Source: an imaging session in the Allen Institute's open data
# The cells that fire when the pattern stops: suppression and release in mouse V1 and LM

When one grating is dropped from a sequence that a mouse has seen hundreds of times, some neurons in its visual cortex fire hard. They look like detectors of a broken expectation. In this mouse the ten strongest all lay in the lateromedial area (LM), and most fired about as hard during a blank that came on schedule every 1.3 seconds. Nine of them belonged to a sparse, deep population that is held down by visual pattern, released in about a fifth of a second when the pattern goes, and often amplified by running.

These cells are one of two overlapping kinds that large gratings suppress. The same session also showed adaptation on two timescales, a strong dependence of responses on where the eye points, and a flash that made the animal brake.

## The circuit and the experiment

Primary visual cortex (V1) receives the main visual input from the thalamus and feeds LM, its neighbour and one of the next stages of processing. Predictive theories propose that such areas learn what comes next and signal departures from it. The simpler view is that neurons report what is on the screen, scaled by what they have just seen and by the animal's state.

The mouse was a 133-day-old female in the Allen Institute's OpenScope programme, in the first session of its series. A fast calcium indicator, jGCaMP8s, was expressed across neuron types and confined largely to cell bodies. Excitatory and inhibitory cells were therefore recorded together and cannot be told apart. The recording followed 999 neurons in V1 and 859 in LM, 9.5 times a second for 74 minutes. Each area was sampled at about 70, 200, 325 and 415 µm, roughly from the top of layer 2 to upper layer 5. The two sites looked at overlapping parts of the screen. Below, "activity" means firing inferred from the calcium signal.

There was no task. For 28 minutes the mouse watched 1,248 repeats of a five-part sequence: full-screen gratings drifting at 90°, 45°, 0° and 45°, then a grey blank, each lasting 267 ms. In 140 repeats the third element was replaced by a 90° grating, a 45° grating, a blank (an omission) or what appears to have been a uniform flash, 35 times each. Gratings in random order came before and after, and later a single grating alternated with longer blanks. Small patches mapped receptive fields at the end.

The basic properties were ordinary. Most cells, 83%, distinguished among grating directions. The mouse ran for two-thirds of the time, typically at 37 cm/s, and running raised total activity about 1.4-fold in both areas.

## Two kinds of suppressed cell

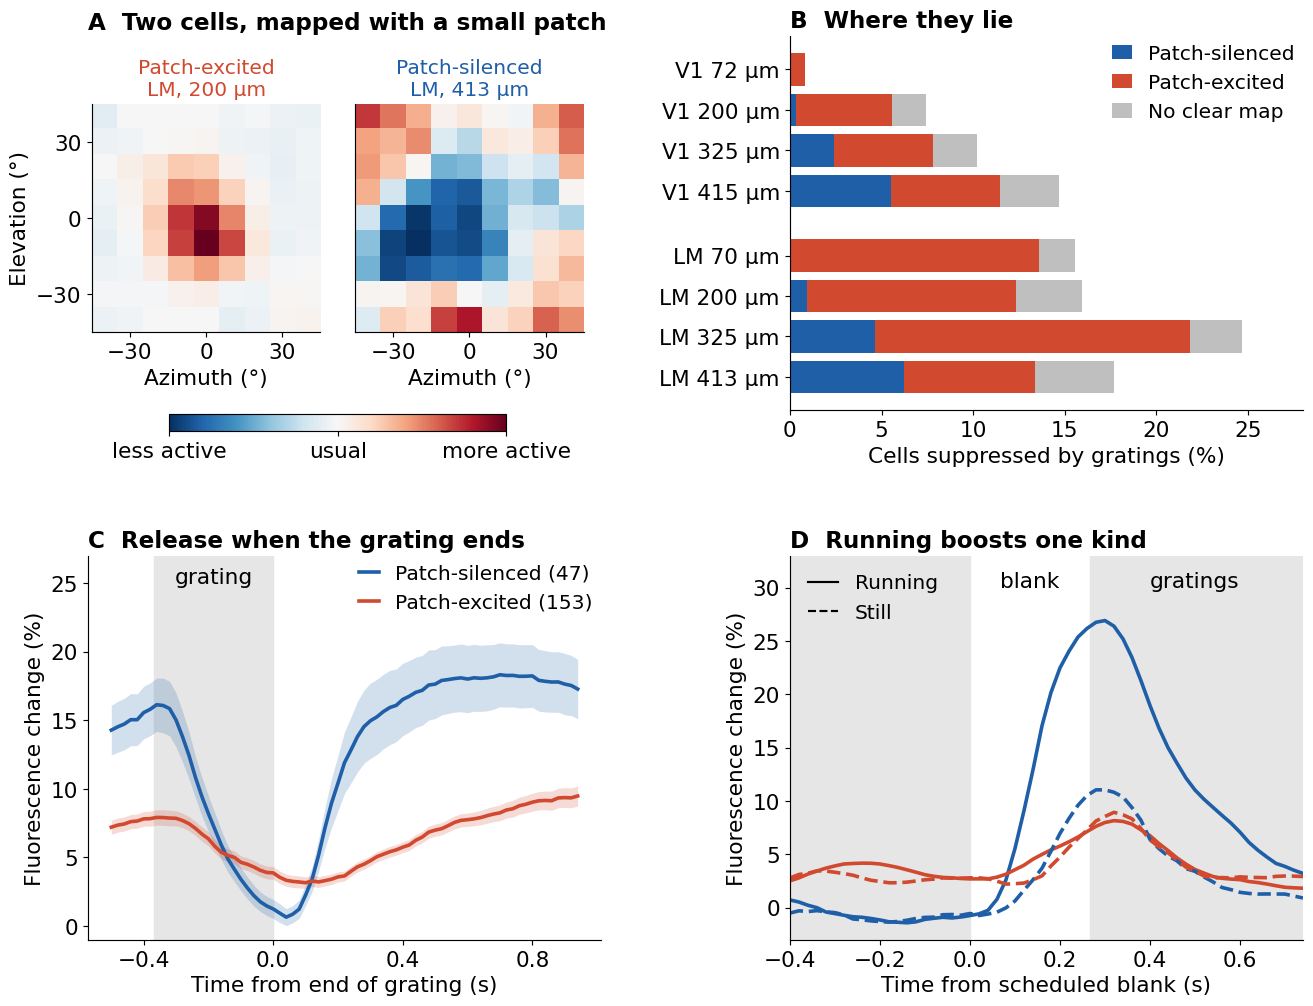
**1. Most cells that a large grating suppresses are excited by a small one.** Full-screen gratings pushed 250 neurons below their activity on a grey screen: 9% of V1 cells and 19% of LM cells. The typical cell fell to about 15% of its grey-screen activity, and three-quarters were below that baseline for all 14 directions tested. Of the cells found to be suppressed in the first minutes, 94% were again below baseline half an hour later. The drop was in the cell bodies themselves, since the surrounding tissue usually brightened slightly.

A patch of grating 20° across sorted these cells into two groups (panel A). For 153 of them, a patch in the right place was excitatory, so they responded in opposite directions to small and large stimuli. For 47, the patch was mainly suppressive too. Their receptive field was a hole, a region where pattern turned them down. The other 50 had no clear map. The groups are probably ends of a continuum. Some maps had both kinds of region, and only about two-thirds of patch-silenced cells were classed alike early and late in the mapping.

The groups lay at different depths (panel B). Patch-excited cells occurred throughout. Patch-silenced cells were absent at 70 µm and made up 0.6% of neurons at 200 µm, 3% at 325 µm and 6% at 415 µm. Both areas showed this gradient.

The patch-excited cells probably have a surround strong enough to overrule their centre. Other work traces surround suppression partly to somatostatin interneurons that pool activity over a wide area (Adesnik and colleagues, 2012). The patches here also had finer bars, faster flicker and lower contrast, so size may not be the whole explanation. The patch-silenced group better fits the classical description of cells "suppressed by contrast". At 2.5% of all neurons, it falls within the 1–5% traditionally reported for such cells in the visual system (reviewed by Millman and colleagues, 2020).

**2. The deep, patch-silenced cells return quickly, and running amplifies many of them.** When a grating ended, the average fluorescence of these cells recovered halfway in 0.20 s. The patch-excited cells took 0.46 s and rose about a third as far (panel C), though individual cells overlapped widely. The difference held among cells at the two deeper levels, so it is not simply an effect of depth. Both groups then stayed active for as long as the blank was followed, about a second. They signal a continuing absence of pattern.

In the scheduled blank, the median patch-silenced cell was 1.8 times as active when the mouse ran as when it stood, while the median patch-excited cell changed little (panel D shows group averages). The same contrast appeared in the longer blanks, though not in the occasional blanks among random gratings. The boost was uneven, and about a third of patch-silenced cells lacked it. It reached fourfold in the deepest LM plane, where other suppressed cells, many with mixed maps, shared it. During gratings the patch-silenced group's fluorescence sat at the same floor whether the mouse ran or not, which argues against brain movement as the cause.

A plausible mechanism is a steady excitatory drive that grows with running, held in check by fast inhibition whenever pattern covers the receptive field. The identity of the cells is a guess. Interneurons that express vasoactive intestinal peptide (VIP) are known to be suppressed by high contrast and recruited by running (Millman and colleagues, 2020). But VIP cells are most common in the upper layers, and these cells were deep. Another interneuron type, or pyramidal cells driven by contrast-suppressed thalamic input, would also fit.

## What happens when the sequence breaks

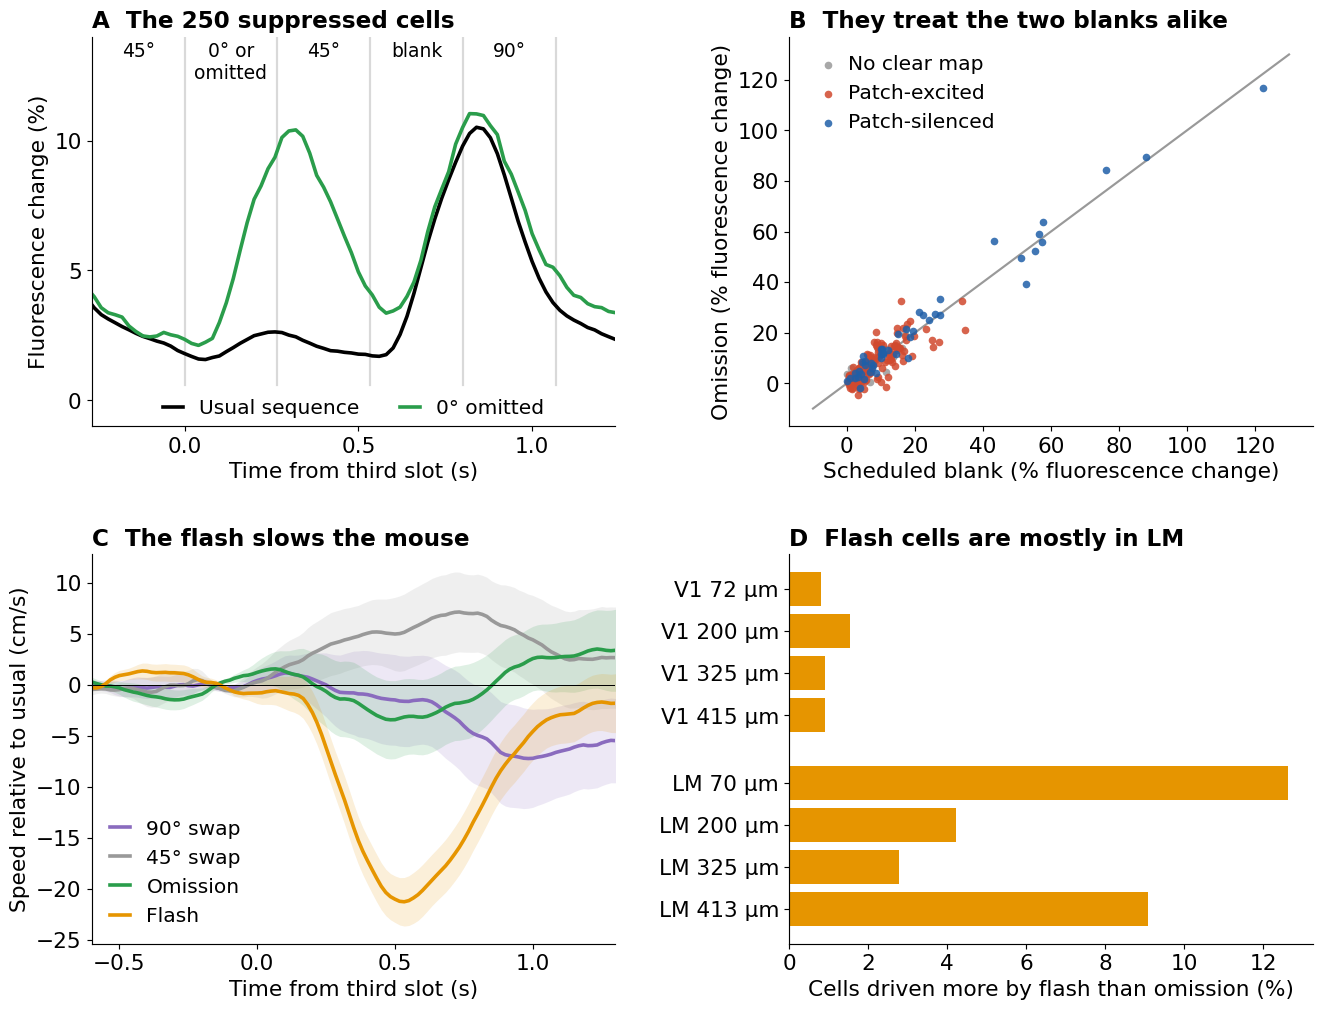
**3. The omission response is mostly release from suppression.** The sequence contains a close control for surprise. The rare omission and the scheduled blank are the same grey screen, last equally long and both follow a 45° grating. One occurs on 3% of repeats and the other on all of them.

The suppressed cells treated them alike (panel A). Their activity during the omission was 1.02 times that during the scheduled blank, with a 95% interval of 0.91 to 1.16. Cell by cell, the two fluorescence responses correlated at 0.96 (panel B). The omission response did not grow over the 28 minutes, as it might have if an expectation were forming.

Across the whole population, an omission lowered activity by 30% relative to the usual grating. It raised activity in 288 cells, and 97% of those were also more active in the scheduled blank than in that grating. Patch-silenced cells, one neuron in forty, supplied 45% of the summed increase.

Some room for surprise remains. Between 16 and 41 cells, depending on the measure, responded more to the omission than to the scheduled blank. That is 1–2% of the population. They may carry a small error signal, or they may reflect the gratings two steps earlier and one step later, which differed. Knudstrup and colleagues (2024, preprint) found that after four days of training V1 responded when a grating stayed on instead of changing. This session shows how large an "omission response" to a blank can be with little or no contribution from learning.

**4. A flash recruits LM and makes the mouse brake.** The protocol calls its fourth substitution a halt, but here that event had no stripes. A trace of its light reached the microscope in every plane, which indicates that the screen brightened.

It was the only substitution that measurably changed behaviour (panel C). On the 27 occasions when the mouse was running, it slowed from 46 to 24 cm/s on average, 18 cm/s more than in comparable ordinary repeats. Braking was clear by 0.27 s and deepest at 0.53 s. It occurred on 25 of the 27 occasions and was as strong in the second half of the block as in the first.

Just after the flash, 6.1% of LM cells were driven more strongly than after an omission, against 1.1% of V1 cells (panel D). The share reached 13% in the most superficial LM plane and 9% in the deepest. These responses outlasted the stray light. They were about three-quarters as large on the eight occasions when the mouse was not running, and spontaneous slowing produced little. The cells were therefore probably responding to the visual event, either the brightening or the return of the grating.

Flashes are known to arrest running through a pathway from visual cortex to the superior colliculus (Liang and colleagues, 2015). The braking here is probably that reflex. Whether the LM cells contribute is unknown. The other substitutions broke the order just as rarely, so a broken order alone explains neither effect. But they were images shown in every repeat, whereas the flash was new, so its novelty may matter as well as its brightness.

## What the circuit keeps from the recent past

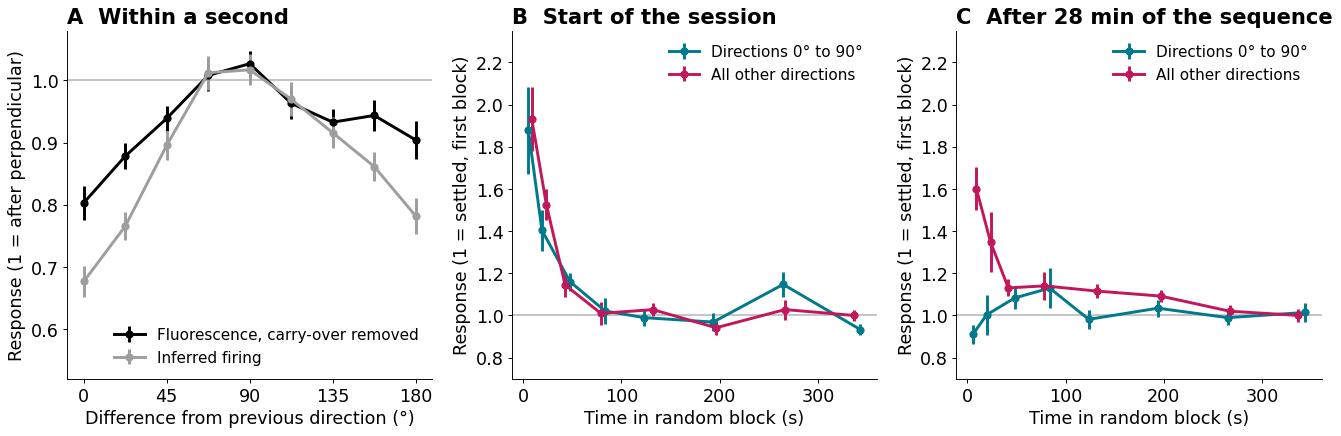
**5. Adaptation runs on two timescales, and the slow form is specific to direction.** In a gapless random stream, the fluorescence response to a grating, with leftover calcium discounted, was 20% smaller after the same grating than after a roughly perpendicular one (panel A). The same bars moving the opposite way cost 10%. Inferred firing gives larger losses, 31% and 21%, but probably overstates them because it assumes that calcium clears more slowly than it did. The loss for a repeated direction survived one intervening grating, at 12% in fluorescence, and was gone after two. This memory lasts under a second and depends on both the angle of the bars and their direction.

A second process took tens of seconds. In the first half-minute of the session, activity evoked by gratings was about 1.7 times its settled size, and it fell with a time constant of 22 s (panel B). That alone could reflect early arousal or the start of imaging. But the same random series was replayed straight after the sequence block, and this time the excess was selective (panel C).

At matched running and pupil size, directions from 0° to 90°, the range the sequence had used, began at 0.91 times their earlier settled size. The other directions began at 1.47 times and lost most of that excess within a minute. Directions exactly opposite to the sequence's range were just as fresh, at 1.45, although their bars had the familiar orientations. The contrast rests on 38 presentations, but it appeared in both areas and in fluorescence too. The directions were interleaved, so general arousal cannot easily explain it.

One guess is that the fast form comes from brief depression of recently used synapses, and the slow form builds up in direction-selective cells according to their own firing. Either way, a direction unseen for half an hour regains its strength, then loses most of the gain within a minute of occasional viewing.

**6. An out-of-place grating evokes about its usual response, with little adaptation.** When 90° replaced the third element, it came only two slots after the regular 90° grating. The fast adaptation seen in random streams predicts 0.68 times the regular activity. Cells responsive to that direction instead gave 0.97 times their response earlier in the same repeat, and 1.12 times that in comparable ordinary repeats (interval 1.04 to 1.21). They were about as active as for 90° in a random stream. The out-of-place 45° grating likewise matched the 45° just before it.

This is weak evidence for sensitivity to order. In inferred firing the scheduled second appearance of 45° did adapt, to 0.77 of the first against a predicted 0.66. But in fluorescence it escaped too, at 1.0 against a predicted 0.82, much like the out-of-place 90° grating, at 1.10 against 0.87. And although the out-of-place response seemed to grow through the block, seven of the first eight swaps happened to catch the mouse standing still. Measured against the regular 90° grating in the same repeat, it showed no trend.

The circuit may exempt an unexpected repeat from adaptation. More simply, cells that have already seen a grating hundreds of times may have little fast adaptation left to show.

**7. Over half an hour, LM fades while V1 as a whole holds.** Across the sequence block, LM activity during the three gratings declined by 15–30%, and fluorescence somewhat less, at matched running, pupil size and gaze. V1 activity changed by between −1% and +6%, although the few responsive cells in its top plane faded too. Part of the LM decline may be optical, since the 200 µm plane dimmed and its responses to the blank also fell by a fifth. But the two deeper planes lost 16% of their grating response while their suppressed cells kept 98% of their response to the blank.

The loss in LM was specific and outlasted the block. Settled responses afterwards were 11% smaller than before for the three directions in the sequence, and almost unchanged for the others. V1 instead became 10–20% more responsive, for unknown reasons, and any deficit for the repeated gratings there could not be told from noise. One guess is that the lasting change lies at the synapses that carry V1's output to LM.

## The same screen is not the same image

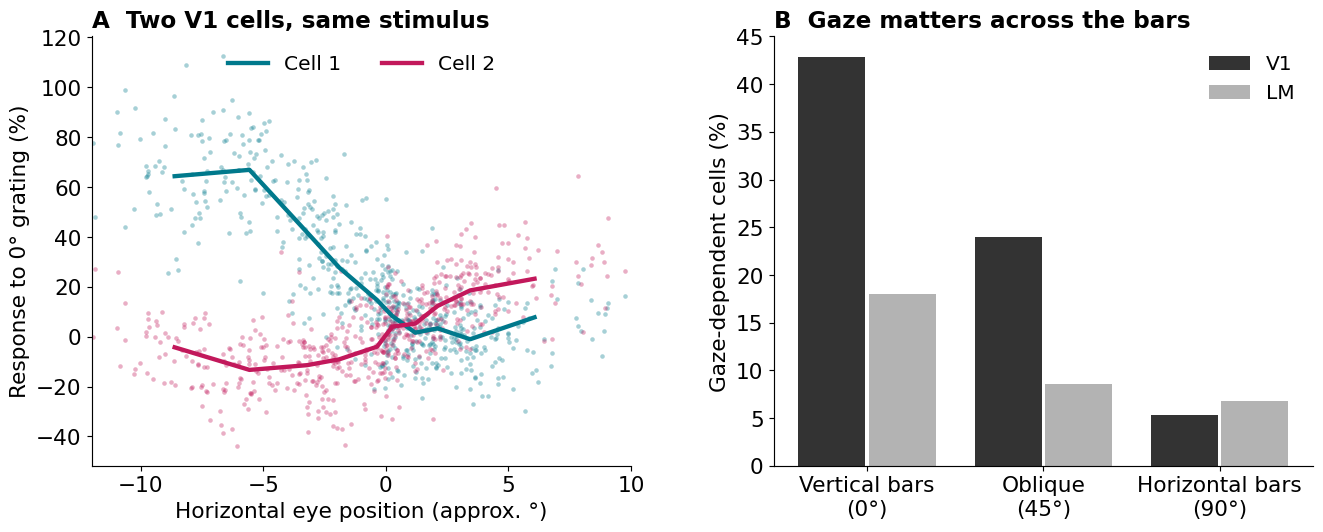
**8. Shifts of gaze switch some V1 cells on and off.** Every grating started with its bars in the same place and drifted only about half a cycle. Meanwhile the eye wandered horizontally over roughly 11–14°, about the width of one bar. For a cell that cares where light and dark fall, identical repeats were therefore different stimuli.

One V1 cell gave a fluorescence rise of about 65% at one eye position and almost none at another, while a second cell in the same plane had the opposite preference (panel A). Among cells responsive to vertical bars, eye position predicted more than a tenth of the trial-to-trial variance in fluorescence in 43% of V1 cells and 18% of LM cells, beyond what running and pupil size explained. In V1 the share was over half at both 200 and 325 µm, and about a quarter at 415 µm. Each cell's preferred side carried over to a later block in 87% of cases.

The geometry points to a visual cause. Horizontal eye movements shift vertical bars across a receptive field but slide along horizontal ones. Accordingly, the gaze-dependent share in V1 fell from 43% for vertical bars to 24% for oblique and 5% for horizontal (panel B). About equal numbers of cells preferred each side, which a general arousal signal would not produce.

This is the expected behaviour of simple cells, which have separate light- and dark-preferring regions. LM probably gains its tolerance by pooling such cells, or through its larger receptive fields. In the typical gaze-dependent V1 neuron, about a fifth of what looks like noise is a report of a displaced image.

## What this session supports

These results come from one mouse, one site in each area and one day. Within those limits, the present image, recent exposure and running account for most of what the cells did when the sequence broke. Evidence for a learned expectation was small and open to other readings.

The clearest result is that the absence of pattern has its own active representation. A few percent of deep neurons in both areas report that their part of the visual field has gone blank, and many report it more strongly when the animal runs. If longer training does create an error signal for missing stimuli, these cells would be a natural place to look for it, because they already fire at the right moment.

